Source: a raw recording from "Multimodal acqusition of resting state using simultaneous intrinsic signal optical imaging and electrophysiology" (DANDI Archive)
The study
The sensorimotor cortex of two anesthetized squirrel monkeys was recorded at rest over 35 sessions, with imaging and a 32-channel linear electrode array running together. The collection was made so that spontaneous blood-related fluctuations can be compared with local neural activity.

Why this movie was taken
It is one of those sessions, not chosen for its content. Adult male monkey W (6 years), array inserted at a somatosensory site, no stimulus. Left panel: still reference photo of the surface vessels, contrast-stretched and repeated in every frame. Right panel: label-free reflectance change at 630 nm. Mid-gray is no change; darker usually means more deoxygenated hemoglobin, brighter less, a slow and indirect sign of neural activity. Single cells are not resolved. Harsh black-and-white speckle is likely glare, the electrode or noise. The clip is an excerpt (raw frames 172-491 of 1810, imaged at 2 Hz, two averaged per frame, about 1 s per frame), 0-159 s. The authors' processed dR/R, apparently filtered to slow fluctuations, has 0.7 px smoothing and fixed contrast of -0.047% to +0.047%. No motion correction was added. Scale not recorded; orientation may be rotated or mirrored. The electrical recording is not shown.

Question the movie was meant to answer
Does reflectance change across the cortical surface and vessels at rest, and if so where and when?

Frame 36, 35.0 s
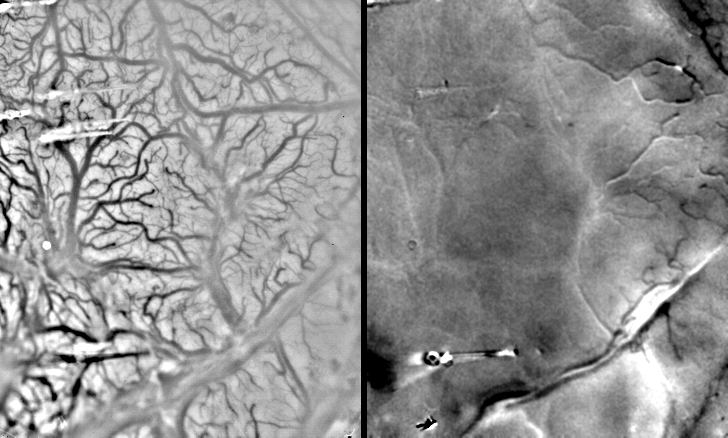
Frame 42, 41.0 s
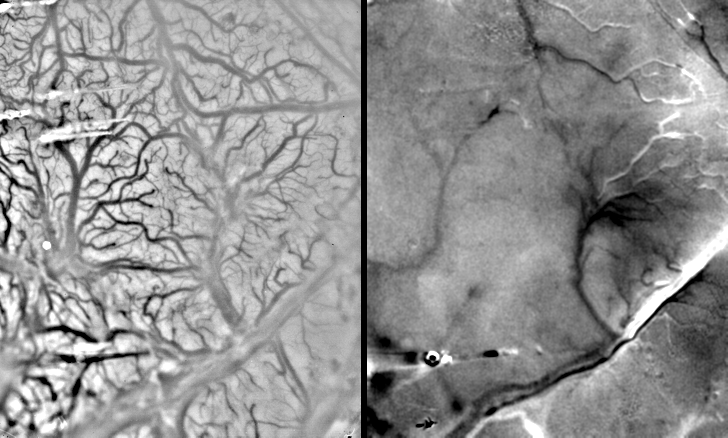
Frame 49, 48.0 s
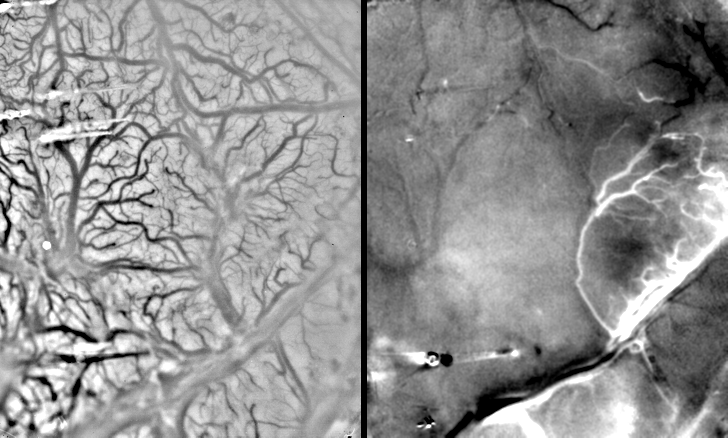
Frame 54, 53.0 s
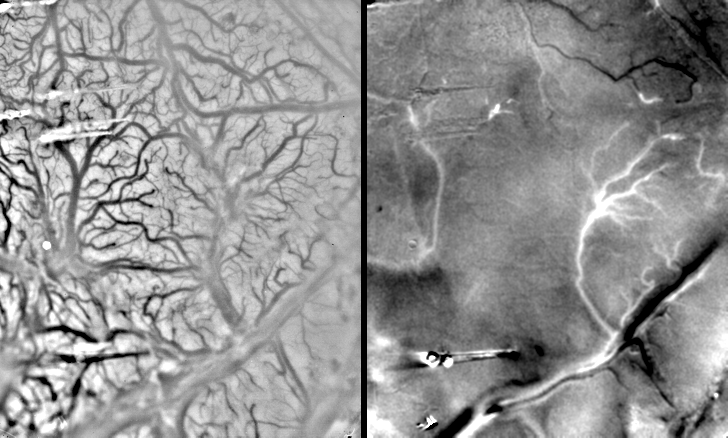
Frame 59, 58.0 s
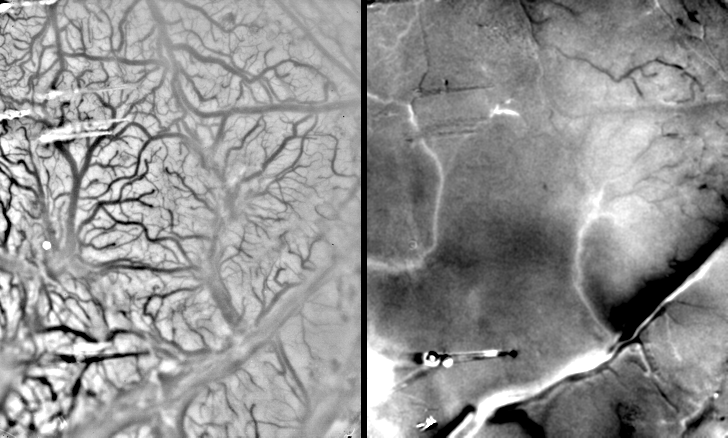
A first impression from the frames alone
The curved vessel looks like an artery and a vein sharing one course, each with its own signal. Seen: the signal alternates between two shapes. At 40-41 s it is a broad, soft dark band with a brush-like fan. At 45 s a thin, sharp bright line runs along its inner side while a dark band persists outside it, and that dark band continues past the junction along the broad oblique vessel in the photo. At 48-49 s only the sharp bright line dominates, and it runs into the thin outer branches and tortuous loop. The soft form recurs at 31 and 58-59 s. A bright-and-dark pair shows along the lower course at 109 s. A soft bright band follows the oblique vessel at 104-109 s. Inference: the soft component is a vein continuing along the oblique vessel, and the sharp component is an artery turning into the outer branches. This could explain why the notes kept changing this vessel's identity and why its fronts seem to run both ways.

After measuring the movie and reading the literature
Two different signals share one brain-surface vessel path
Along one curved vessel on a resting monkey's brain, a thin line tied to its side branches and a weaker band on its left often change at different times, but whether these are an artery beside a vein was not established.

The reader proposed that one curved vessel is an artery and a vein running together. The tests that the claim needs are a green-light or dye image, which does not exist here, and a repeatable link of the side band to the oblique vessel, which came out mixed. Two signals are seen; their identity is not.

In frames 43-47 a thin bright line extends from the outer branches down the curve while a dark band remains on its left. The opposite-sign band is more often left-only than right-only in 9 of 9 thirds of the curve, over 3 of 3 movies of this vessel. Control vessels also have side bands, on varying sides. This is one vessel in one animal.

In main, a seed on the branch peaks on the line and a seed on the oblique vessel peaks 2-3 pixels to its left in 4 of 5 segments. Only 3 of 5 exceed the two-sided null, and shifted seeds lean left too. A high-pass version failed, and 0 of 10 segments in the other two movies gave a positive peak with the same seeds. Local-contrast seeds give weak peaks there, at or beyond the vessel edge. Line and band are uncorrelated in local contrast (0.10), but the raw band and curve correlate 0.60 in main.

One part is wrong. The brush-like fan is not soft: it follows the sharp line and explains 53-65% of it in main. Much of the change from dark to bright is therefore the same branch system changing sign.

I rank a thin artery beside a broader vein first, at about 38%. The sharp vessel is tortuous, the lower photo vessel is wider than the line, and the curve leads the fan slightly in two movies. Against it, the fan leads in main, the outer branch leads the lower curve in two movies, whereas rat arterial vasomotion is proximal-first, and the band is off-centre. A border between two tissue territories is nearly as likely (35%), because the band correlates with loop and left tissue in all three movies. A single vein with unmixed lanes (18%) fits the peak order in the replicates, but only 2 of 12 segments fall below 0.05 against shifted times. Motion is less likely but could not be tested on raw frames.

Smoothing and averaging should not move a peak sideways; slow filtering could shape the signs and lags, and 160 s holds few cycles. The record does not discuss this. The nearest opened paper, PMC12715225, already separates arterial and venous slow signals in rats. What remains new is a small, unexplained side signal.

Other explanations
1. One vessel at a border between two tissue territories, the tissue making the side band: about 35%. For: the outer map covers loop tissue with opposite sign on the left; the left band correlates 0.42-0.49 with loop tissue and 0.21-0.59 with left tissue in 3 of 3 movies, against 0.30-0.58 with the oblique vessel; replicate oblique peaks fall at or outside the vessel edge; controls need a second component too. Against: a narrow peak at -2 to -3 px in main.
2. One vein with side-by-side unmixed streams: about 18%. For: lateral order oblique < outer branch < fan matches the joining order, outer<fan bootstrap 1.00 in 8 of 8 segments of 867/876; outer+fan explain 73-90% of the line there; distal leads in main and 867. Against: outer<fan only 0.53-0.68 in main; shifted-time nulls give the same order at p 0.00-0.21, below 0.05 in 2 of 12 segments; curve leads fan in 867/876 and loop tissue is inverse. A parent artery would also share signal with its branches, so the R2 is not decisive.
3. Diameter change or small movement of one vessel: about 9%. For: paired stripes along the trunk. Against: single-lobed offset peak with a distant partner in main. Not testable directly without raw frames.

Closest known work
PMC12715225 (opened, passages): anaesthetised rats, optical imaging with electrodes. Total haemoglobin vasomotion follows the middle cerebral artery, deoxyhaemoglobin aligns more with draining veins; proximal leads distal by 0.95 s. Same: slow signals differ between vessel trees. Differs: species, several wavelengths, labelled arteries and veins, near 0.1 Hz. Left as new: only a left-sided second signal a few pixels from one vessel in a squirrel monkey, its cause unknown.
PMC6099526 (opened, passages): slow oscillations on human cortex with overlapping regions of different frequency and phase; arteries may or may not take part. No paired vessel.
PMC11931294 (opened, passages): separate artery, vein and draining-vein signals in mouse during locomotion; no shared course.
Listed, not opened: PMC12361817, PMC12096159. Searches for unmixed venous streams found nothing relevant.

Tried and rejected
First ICA maps were blank from scaling and were redone. SIFT unavailable, ORB used. High-pass independent seeds failed to find the outer band, a negative result. Raw oblique seeds, which include tissue, gave negative loadings in 867/876, also a negative result. Profile rank did not discriminate because controls also need a second component. Lags did not settle identity: near zero within the curve at 1 s frames, and vessel-tissue lags differ between movies. Processing: two-frame averaging and 0.7 px smoothing blur the line but should not shift it sideways (inference); slow filtering can create ringing and cyclic lags, so opposite signs and leads of several seconds may partly reflect it; dR/R and the 160 s excerpt hide motion and give few cycles. Raw frames were not available.

